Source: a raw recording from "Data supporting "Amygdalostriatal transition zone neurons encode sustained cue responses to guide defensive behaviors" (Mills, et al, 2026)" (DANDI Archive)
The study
The authors image calcium in Drd1a- or Drd2-expressing neurons of the amygdalostriatal transition zone (ASt), between amygdala and tail of striatum, in freely moving mice during a reward-tone and shock-tone task, asking how these cells represent threat and reward cues and how this relates to defensive behaviour.

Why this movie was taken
It is one of many trials (imaged trial 13 of 30), from an unpaired control: tones do not predict reward or shock. Male Drd2-Cre mouse J633; the tone is the control counterpart of the shock tone. It was not chosen for what it shows and may be uneventful. One-photon head-mounted Miniscope; the indicator (not named) brightens when a neuron is active. Left: fluorescence, mostly out-of-focus glow. Right: change from each pixel's baseline (30th percentile in this clip), smoothed, diffuse background subtracted, very narrow display range (-0.1 to +1.1 raw units); active cells would be bright spots, paired light/dark edges residual motion. Motion-corrected by the authors. 159 frames, 0 to 21.07 s, two raw frames averaged per frame. Tone starts at 8.8 s, nominally 10 s; shock or reward deliveries not logged. In reward port 0.0-14.4, 15.6-18.0 and 20.0-21.1 s. Scale not recorded.

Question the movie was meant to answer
Does activity of Drd2 ASt neurons change around a tone that predicts nothing, and if so, when and where?

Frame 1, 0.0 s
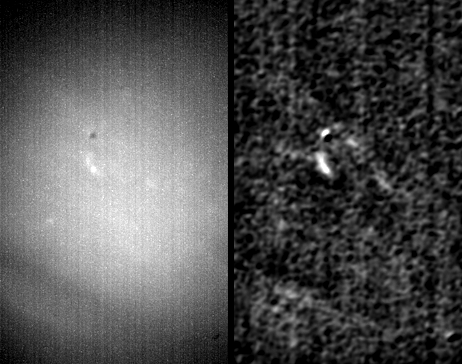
The Drd2-expressing neurons of the ASt, filmed here, are probably mostly medium spiny projection neurons, the striatal type that inhibits its targets with GABA. In striatum generally, these cells rest at a hyperpolarised potential and need a few strong inputs to reach threshold (PMC11057506). In ASt slices, auditory thalamic fibres excited every neuron sampled, and D2-expressing cells appeared to be the main source of enkephalin (PMC13684785, a preprint), so sound has a direct route to them. Dopamine acting on D2 receptors tends to lower their excitability. Spiking opens voltage-gated calcium channels, and the indicator follows the calcium rise with a lag, so it reports bursts better than single spikes. Because the tone predicts neither shock nor reward in this mouse, a response to it would point to sound, novelty or ongoing behaviour rather than learned threat.

The mouse is in the reward port, 8.8 s before the tone, and most of the population shows no resolvable activity above the diffuse glow. One elongated structure is well above its own baseline and also bright in the fluorescence, so it is probably an active neuron, or two adjacent ones, with elevated calcium. Two fainter patches beyond it, also over fluorescent spots, may be weaker activity. The dark speck next to this structure has paired light and dark edges, but it is probably dirt on the optics, slightly offset by the motion correction. Its edges warn of head movement; a shift this small does not account for the brightness of the whole structure.

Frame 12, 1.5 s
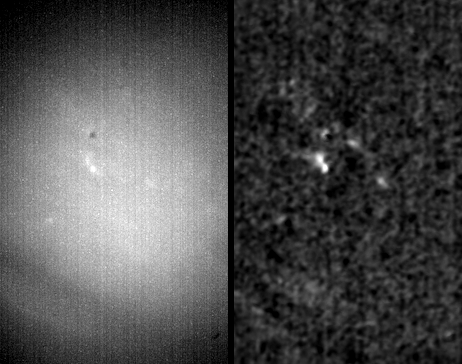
The same few Drd2 neurons probably stay active while the mouse waits in the port, with the tone still more than 7 s away. The elongated structure remains above its baseline throughout, as do the two fainter patches beside it. Meanwhile the paired edges around the dark speck weaken markedly by 1.5 s, and the streaks along the tissue band far below fade. Displacement therefore lessens while these signals remain, which makes calcium a better explanation than it seemed at 0.0 s, though slight residual motion persists.

The elongated structure now shows two lobes, which could be two neighbouring neurons or one soma with a thick proximal dendrite; the change in shape may also come from the tissue settling. Indicator signals typically outlast the spikes that cause them, so a plateau of 1.5 s could reflect repeated firing or slow decay from an earlier burst. The rest of the population shows no clear recruitment; faint patches beyond the speck are too weak to call. Whatever drives this activity, it is not the tone.

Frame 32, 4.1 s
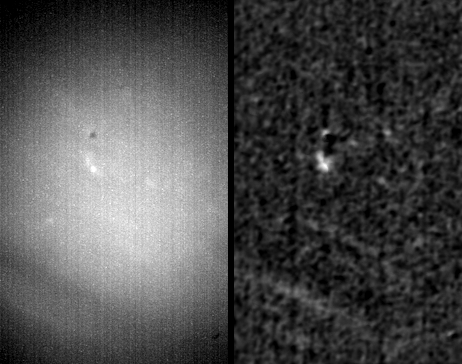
One Drd2 neuron probably fires a brief burst while the mouse waits in the port, and two others are quietening gradually. A small spot beyond the two faint patches starts to rise just after 2.1 s, is more than half-way up by 2.4 s and is brightest at about 2.9 s. It then declines slowly and is still at a little over half its peak at 4.1 s. A rise of under a second followed by a much slower decay at a fixed place is what spiking followed by calcium clearance would give. The oblique streak running into the spot near its peak might be a neurite, but could also be a shifted tissue edge.

The two patches fall steadily to about half their starting level by 4.1 s without reaching baseline, as expected if their calcium is decaying after earlier firing. The elongated structure stays bright with little net change in its total fluorescence. Edges around the neighbouring speck and streaks along the band return, but the movement is too small to explain a signal this large and can mainly alter its outline. With the tone still 4.7 s away, this sparse turnover is a measure of spontaneous or behaviour-linked activity against which to judge any tone response.

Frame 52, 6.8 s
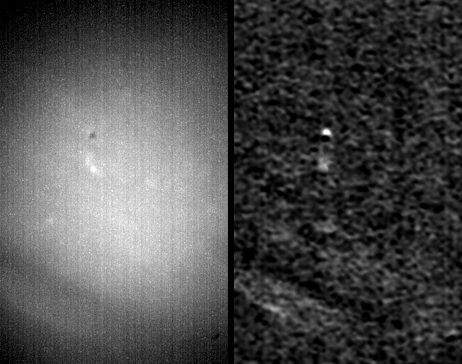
The most persistently active Drd2 neuron, or pair, is probably coming down slowly from a raised calcium level. The elongated structure declines gradually, from about 0.8 raw units above baseline at 4.1 s to about 0.5 at 6.8 s, and it does so through stretches when the speck and band edges are weak, such as 5.1 s. Its fluorescence summed over the whole cell falls as well, which a small sideways shift would not cause. Reduced firing followed by calcium extrusion and reuptake could produce this; slow bleaching or defocus could contribute. The strengthening light and dark edge at the speck by 6.8 s, with the returning band streaks, reflects head movement, so the bright spot beside the speck is not a newly active neuron.

The neuron that flared earlier keeps fading, to about a quarter of its peak by 6 s; a slight rebound at 6.5–6.8 s coincides with movement and is too weak to call. Two weak patches at 5.5–5.9 s lie over spots already visible in the fluorescence, so they may be cells with slight activity or shifted bright tissue. The earlier faint patches remain only slightly above baseline. With the tone still 2 s away, no population-wide recruitment is visible, and any decline here cannot be tone suppression.

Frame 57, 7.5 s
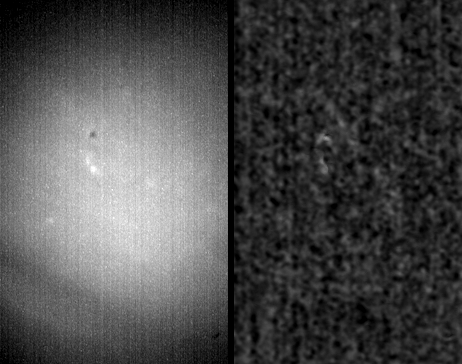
Head movement eases in the last second or so before the tone, and the most persistent Drd2 neuron, or pair, falls to about a quarter of its starting signal. The bright spot at the speck shrinks and is nearly gone by 7.3 s, as the streaks along the band also disappear. This joint loss strengthens the reading that the spot was a shifted speck rather than a firing neuron.

The elongated structure dims over the same half second to a thin, weak trace. Because that step coincides with settling, part of it may be a change in position or focus. It nevertheless continues a decline under way for several seconds in the cell's total fluorescence, as slow calcium clearance after firing stops would give. The cell is still bright in the fluorescence, so that brightness may reflect strong indicator expression or tonic calcium rather than a new burst.

A place just beyond the speck begins to lift weakly above background from about 7.3 s, which could be the start of activity in another neuron but is still close to the noise. A faint patch over another fluorescent spot at 7.1–7.2 s is too brief and weak to call activity. With the tone 1.3 s away, the rest of the population is quiet, giving a cleaner reference for any response.

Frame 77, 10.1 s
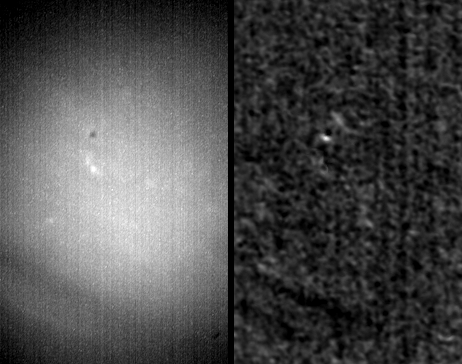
One Drd2 neuron beyond the speck probably fires a burst, and it does so before the tone. The weak rise noted at 7.3–7.5 s turns steep after 7.7 s and becomes a compact, bright spot that peaks at about 8.4 s, when the edges at the speck are weak. It holds near its peak as the tone starts at 8.8 s, then decays slowly; at 10.1 s it is more oblique but still a little over half its peak. A fast rise, then a decline with a time constant of about 2 s, fits spiking followed by calcium clearance. The early onset rules out the tone as its trigger, and the smooth decline need not be tone suppression.

Around tone onset the head moves slightly again. The light-dark pair at the speck is strong from 9.2 s and the band edges are clear at 10.1 s, so the bright spot at the speck and the elongated structure's flicker are probably mostly displacement. Faint patches at 8.8 and 10.1 s, some over fluorescent spots, do not persist long enough to call activity. In the first 1.3 s of tone, no recruitment is resolvable, though weak or sparse responses could be missed.

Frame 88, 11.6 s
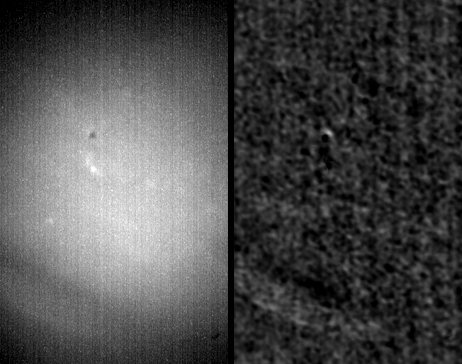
The Drd2 population still shows no resolvable response 1.5 to 2.8 s into the tone; what changes here is mainly tissue position. From 10.4 to 11.1 s the persistently bright neuron, or pair, brightens along one flank and drops below baseline along the other, as expected if a bright cell shifts sideways without firing. Both flanks vanish by 11.3 s, an abrupt loss that fits the tissue moving back better than gradual calcium clearance. The dark flank therefore should not be read as tone-evoked inhibition. A spot already visible in the fluorescence brightens at 10.9–11.1 s and disappears with them, so it is probably displaced too.

By 11.6 s the light and dark sides at the speck have swapped and the band edges return, indicating a shift in another direction, perhaps from head movement in the port. The neuron that fired before the tone is still clearing its calcium: its signal keeps falling smoothly, from about 0.4 to 0.25 raw units above baseline, about a third of its peak at 11.6 s. It is now hard to see against the background, but the steady decay shows no step attributable to the tone. Weak responses could still be hidden by this motion.

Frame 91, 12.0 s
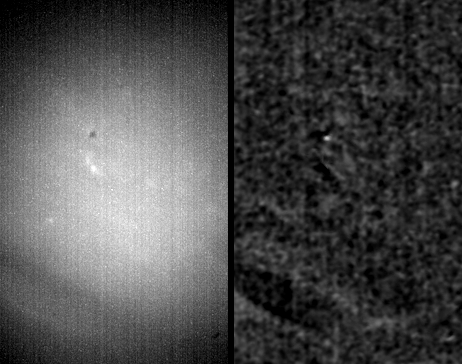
The Drd2 population still shows no resolvable response about 3 s into the tone; the tissue itself rocks from one side of its usual position to the other. The light and dark sides at the speck fade by 11.9 s and return reversed at 12.0 s, while part of the tissue band that was bright at 11.6 s turns dark. Such a matched reversal in structures far apart points to the brain moving under the lens, probably with a head movement in the port.

The persistently bright neuron, or pair, drops below baseline along one flank at 12.0 s, beside a thin brighter line, yet stays bright in the fluorescence. A drop within about 0.13 s is faster than calcium clearance usually appears with these indicators, so this is not evidence of tone-evoked inhibition. A faint spot at the far edge of the field appears only at 12.0 s, too briefly to call firing.

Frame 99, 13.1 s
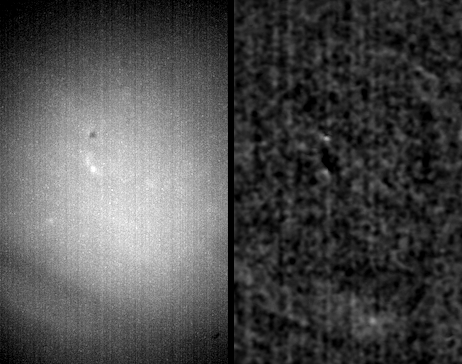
The most persistently bright Drd2 neuron, or pair, develops a dip about 3.7 s into the tone, but its calcium probably does not fall. The tissue returns toward rest by 12.4 s, with the dark stretch of the band gone. Part of the structure then drops below baseline at 12.5–12.7 s, while the edges at the speck and band stay weak. Reduced firing followed by calcium clearance could do this. However, the fluorescence summed over the whole cell stays level through the dip, and a small bright rim grows along the opposite flank, so light is being moved around rather than lost. A slight sideways or focal shift is likelier than tone suppression, especially as the speck's bright edge returns at 12.9 s. The cell has also declined slowly since well before the tone, so it now sits close to its own baseline, where small shifts show up easily as dips.

Near the band, a broad, faint glow strengthens by 12.9 s and holds a compact spot at 13.1 s. This could be an out-of-focus neuron starting to fire, but the glow changes position and the band edge is returning, so displacement is as likely. No population-wide recruitment appears.

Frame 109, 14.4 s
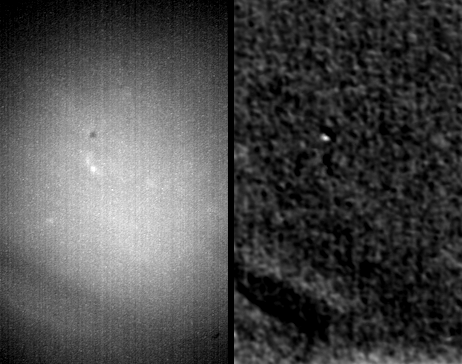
The Drd2 population still shows no resolvable recruitment 4.3 to 5.6 s into the tone, and the dominant change is brain movement as the mouse leaves the port at 14.4 s. Between 14.1 and 14.4 s the band darkens sharply beside a brighter flank, while the speck keeps its strong bright edge. If the band is a blood vessel, dilation could darken it, but that usually takes longer and would not explain the speck.

The persistently bright neuron, or pair, stays partly below baseline until about 14.0 s, then largely recovers by 14.4 s. A pause in firing could last this long, but the fluorescence summed over the cell changes by no more than 1–2% throughout, and the recovery comes with a shift, so displacement is the better reading and no decrease in activity needs explaining. The compact spot near the band also fades by 13.7 s as the glow reorganises along the band's edge, so it was probably not a firing neuron.

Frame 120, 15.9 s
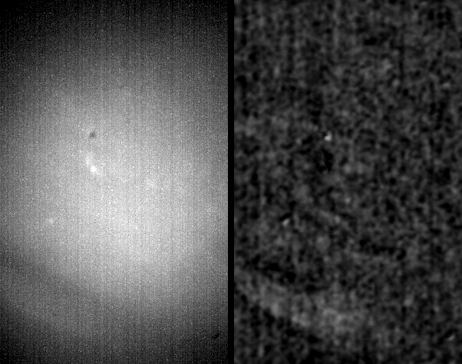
The Drd2 population still shows no resolvable recruitment 5.6 to 7.1 s into the tone. The brain instead shifts further while the mouse is out of the port and snaps back just after its return at 15.6 s, in the fastest locomotion of the trial. The band stays dark beside its bright flank through 15.6 s, weakening briefly at 14.9 s, and the speck's bright edge strengthens. By 15.9 s the dark band has become a broad, faint glow and the speck's edge has nearly gone. This match to behaviour suggests that head movement sets the offset, and so rapid a reversal argues further against vessel dilation.

The whole field also brightens by a few per cent from 14.7 to 15.1 s and falls back. A change this uniform and this brief, in the middle of a shift, is more likely altered focus or stray light than the population firing together. The persistently bright neuron, or pair, shows only weak, patchy dips and a thin streak at 14.9 s, with no new burst. A small spot beyond the speck at 15.3–15.6 s is not a neuron: it is the bright edge of another small dark mark that shifts with the speck, and it goes when the speck's edge goes. At 15.9 s a fluorescent spot gains paired light and dark edges, indicating displacement rather than activity.

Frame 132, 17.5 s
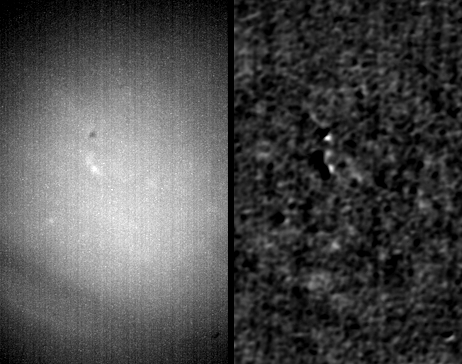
The Drd2 population still shows no resolvable recruitment 7.1 to 8.7 s into the tone, while the tissue moves repeatedly although the mouse stays in the port. The light and dark sides of the band sharpen at 16.1 s, fade by 16.7 s, return at 16.9–17.2 s and are gone at 17.5 s. Port occupancy therefore does not fix tissue position as closely as I suggested at 15.9 s; licking or small head movements could contribute.

From 17.3 s the persistently bright neuron, or pair, turns dark along one flank, and by 17.5 s bright along the other. Two other fluorescent spots darken on the same side, so a common sideways shift explains this better than firing or inhibition. An oblique streak beside the neuron brightens with these flanks at 17.2–17.5 s; it could be a neurite filling with calcium, but its timing favours the same shift. The speck is displaced the other way, as expected if it is dirt on the optics, carried along when the images are realigned to the tissue. It therefore tells when the head moves, not how far the cells themselves are out of place.

A faint compact spot near the band stays in place at 17.2–17.5 s, even as the band edges vanish. It could be weak activity, but it barely exceeds background.

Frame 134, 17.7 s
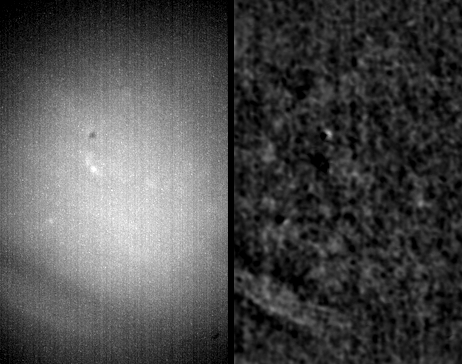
The Drd2 population still shows no resolvable recruitment 8.9 s into the tone, and the brain shifts again just before the mouse leaves the port at 18.0 s. The tissue holds its displaced position through 17.6 s. By 17.7 s the persistently bright neuron, or pair, has lost its bright flank and kept a smaller dark one, while the tissue band turns bright beside a darker margin. So many structures changing together within about 0.13 s fits movement under the lens far better than firing or vessel constriction.

The remaining dark flank could in principle be low calcium, but another fluorescent spot keeps its dark side and thin bright edge too, so incomplete realignment is likelier than inhibition. The faint compact spot near the band, which I left open as weak activity at 17.5 s, dims at 17.6 s and is only a diffuse patch at 17.7 s. That weakens the case for firing, although a signal so close to background cannot settle it.

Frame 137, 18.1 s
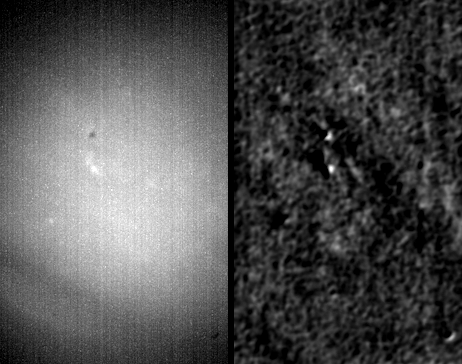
The Drd2 population still shows no resolvable recruitment 8.9 to 9.3 s into the tone; the abrupt change is another brain shift as the mouse leaves the port. The tissue hardly changes at 17.9 s. By 18.0 s, the recorded exit, the persistently bright neuron, or pair, gains a bright spot opposite an enlarged dark flank, while the band's bright glow disappears. The new pattern holds at 18.1 s. A burst could brighten one lobe this fast, but the cell's total fluorescence does not rise, and the paired dark flank and simultaneous distant changes favour displacement.

The oblique streak beside this neuron, seen at 17.2–17.5 s with the earlier shift, reappears at the same place with this one, and a broad dark swath opens beyond it. The streak could be a neurite and the swath a vessel or out-of-focus tissue, but their return each time the neuron shows the same paired flanks argues against firing or population-wide inhibition. At 18.1 s the whole field also brightens by a few per cent within a frame or two, too abruptly for pooled neuronal calcium. A second dark speck, far from the first, gains a bright edge on the same side, opposite to the neuron's apparent shift. This supports the view that the specks are on the optics.

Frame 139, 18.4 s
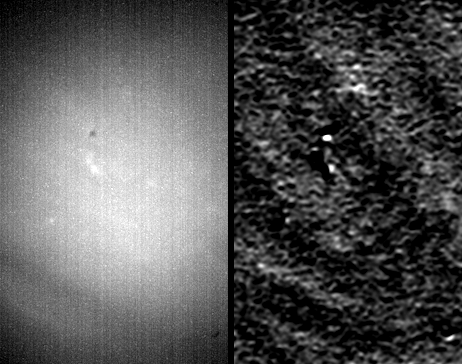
The Drd2 population still shows no recruitment that can be trusted 9.3 to 9.6 s into the tone; an abrupt brain movement, while the mouse is out of the port, dominates. Two small adjacent spots beyond the speck brighten from 18.1 to 18.4 s and could pass for neurons starting to fire. They lie over small dark marks that shift with the speck, and their bright edges grow as the speck's does, so they are probably dirt on the optics rather than cells. Displacing those marks by the amount the speck has moved reproduces most of their brightness.

At 18.4 s the band regains a bright flank, both specks' bright edges turn to a new orientation, and the background coarsens into ripples. The whole field jumps about 7% above its level at 18.0 s, unevenly across the field. Pooled calcium from many neurons would not normally rise and fall within a few tenths of a second, so stray light or a change of focus is likelier than mass firing. The persistently bright neuron, or pair, keeps its bright spot and dark flank, so it adds no new burst. The oblique streak beside it loosens into the coarsened background, favouring displaced tissue over an active neurite.

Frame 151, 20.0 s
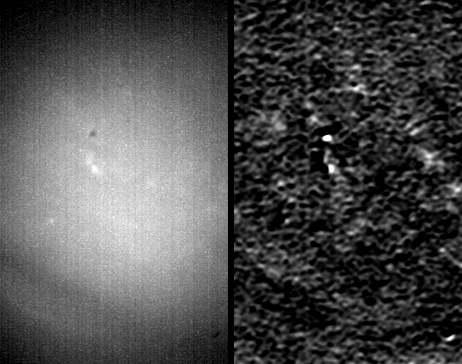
Drd2 activity late in the tone is not established, but a few places begin to brighten as the mouse approaches the port. The two spots beyond the speck stay from 18.4 to 19.7 s and are dimmer by 20.0 s, exactly as the speck's bright edge and the background ripples grow and relax. This is a slow return of the optics' offset toward normal, not calcium clearance in two neurons. During the largest offset, at about 18.7–19.3 s, the persistently bright neuron, or pair, and some other fluorescent spots are slightly dimmer overall, which suggests that focus changed as well. The field's brightness also flickers by several per cent. No response to the nominal tone end at 18.8 s is visible.

Between about 19.2 and 19.9 s three patches away from the dark marks brighten in place: an oblique one and a compact one toward the far edge, and a weaker one on the opposite side of the field. The in-plane offset does not predict any of them, so they could be neurons becoming active. They rise before the recorded port entry at 20.0 s, so entry itself did not trigger them; approach or running could have. Tissue brought into focus remains a serious alternative while the bright neuron still keeps its paired edges.

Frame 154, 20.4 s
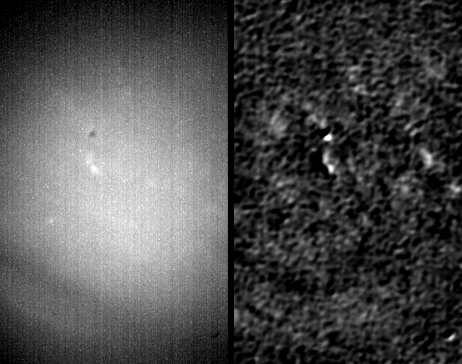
Two or three Drd2 neurons may be weakly active as the mouse settles back into the port, more than a second after the nominal tone end. The oblique and compact patches toward the far edge stay in place through 20.4 s while the band's edges remain weak and the background ripples soften, and neither lies over an obvious bright spot in the fluorescence. The weaker patch on the opposite side persists too. That persistence as the movement eases favours a modest, sustained calcium rise over a passing shift. However, all were bright before the recorded entry at 20.0 s, so they are better linked to approach or running than to arrival. The compact patch dips by about a quarter at 20.3–20.4 s, and the oblique one narrows into a streak, so displaced out-of-focus tissue remains possible.

The persistently bright neuron, or pair, gains a longer bright rim by 20.3 s opposite its dark flank. Its total fluorescence also recovers as the offset shrinks, which fits the cell coming back into focus better than a new burst. The two spots beyond the speck fade with the speck's offset, in keeping with dark marks on the optics. No population-wide recruitment is resolvable.

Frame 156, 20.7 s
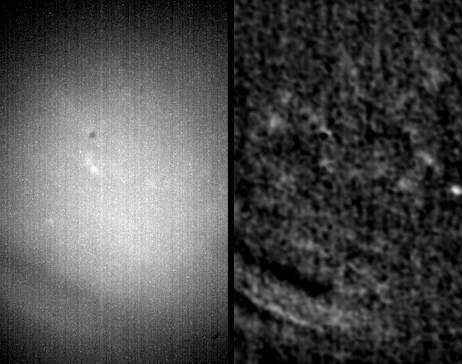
One Drd2 neuron at the far edge of the field is probably active as the mouse sits in the port, nearly 2 s after the nominal tone end. Its spot, bright since about 19.6 s and so already before re-entry, brightens again from 20.4 to 20.7 s and becomes more compact, even as the background ripples soften. A second step on a raised level fits further spiking before the first calcium rise has cleared. The oblique patch beside it falls by more than a third over the same interval. That divergence argues against one common shift producing both, and suggests the oblique patch was either decaying calcium or tissue leaving focus. A rounder patch nearby, over a faint fluorescent spot, is slowly strengthening.

The persistently bright neuron, or pair, loses its bright rim and dark flank by 20.7 s, and both specks' bright edges shrink or vanish, confirming that its recent paired signal was mainly displacement. With the cells back near their usual position, the edge spot cannot be put down to the large earlier offset. The tissue is not fully at rest, however: the band gains a sharp dark margin by 20.5 s, so movement could still contribute. No population-wide recruitment appears.

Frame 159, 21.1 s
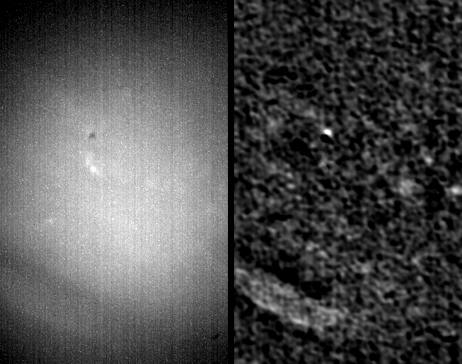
At least one Drd2 neuron at the far edge of the field is probably still active about 2.3 s after the nominal tone end. Its spot dips only slightly after 20.7 s and holds most of its peak at 20.9 and 21.1 s, in place and without a dark partner, so there is too little decline to call calcium clearance. A rounder patch beside it, over a faint fluorescent spot, has been rising since about 20.1 s and is clearest at 21.1 s. That favours a second weakly active cell, while the oblique patch has shrunk to a dot.

The head moves again, so neither trend is certain: the speck's bright edge returns strongly by 20.9 s, the band brightens beside its dark margin and the background coarsens. The persistently bright neuron, or pair, is slightly brighter overall than before the mouse last left the port, but too little to call a new burst.

Across this trial, activity is sparse. Its clearest events come before the tone, or begin after the nominal tone end, and no resolvable population response is locked to it. One trial with this much motion cannot exclude weak responses.

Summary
Drd2-expressing ASt neurons are probably mostly GABAergic medium spiny neurons, which in striatum need strong excitation to fire (PMC11057506); in ASt slices, all neurons sampled received auditory thalamic input (PMC13684785, a preprint). Spiking raises calcium, which the indicator reports with a lag and slow decay. Here most of the population stays below the detection limit. While the mouse waits in the port, one persistently bright neuron, or pair, starts well above baseline and declines gradually until about 12–13 s, with movement altering its outline more than its total signal. Two fainter patches decline as well. One small spot rises from 2.1 s, peaks near 2.9 s and fades over about 3 s. Another neuron lifts from about 7.3 s, peaks at 8.4 s, before the 8.8 s tone, and decays with a time constant of about 2 s, well into the tone. During the tone, brain movement dominates, with abrupt paired changes around port exit at 14.4 s, return at 15.6 s and exit at 18.0 s, and also while the mouse stays in the port. Two spots that brighten at 18.1–18.4 s are probably dark marks on the optics. Between 19.2 and 19.9 s, before port re-entry at 20.0 s, three patches brighten; one at the far edge stays bright to the end, with a possible second active cell beside it.

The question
The movie answers this partly, and only for one trial. I see no resolvable population response locked to the tone: none of the local rises in its first 2 s approaches the size of the two pre-tone events. In one shock-tone trial from another Drd2 mouse, by contrast, a strong rise follows tone onset, so a response of that size would have been seen. The clearest event near onset begins before the tone, so the tone did not trigger it, and its smooth fading need not be suppression. The dip in the bright neuron at 12.5–14.0 s leaves its total fluorescence almost unchanged, so it is displacement rather than inhibition. The far-edge signal starts at about 19.5 s, after the nominal offset. Weak, sparse or out-of-focus responses remain possible. Absence of learned-cue coding cannot be concluded without paired trials and repeats.

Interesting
1. A neuron beyond the speck probably fires just before the tone. This could be spontaneous or reflect waiting, licking or timing of the trial. I am moderately to highly confident in the activity, but not in its cause. Aligning this cell across all 30 trials to tone, licks and head acceleration, with varied intertrial intervals, would separate these.

2. Far-edge activity begins about half a second before port re-entry, perhaps reflecting approach, running or reward expectation. Confidence is low to moderate: the in-plane movement does not predict it and it outlasts the largest offset, but focus also changed at that time. Comparing entries with and without tones, and adding a calcium-insensitive reference channel, would test it.

3. The persistently bright neuron, or pair, stays bright in raw fluorescence while losing about 10% of its excess over its surroundings by mid-tone. It could have tonic calcium that slowly falls, strong indicator expression or poor health. The faint patches lose a larger fraction, and the whole field only about 1%, which argues against uniform bleaching alone, though slow defocus could contribute. Confidence in any one explanation is low. Checking it across sessions, then using histology and slice recording, could distinguish them.

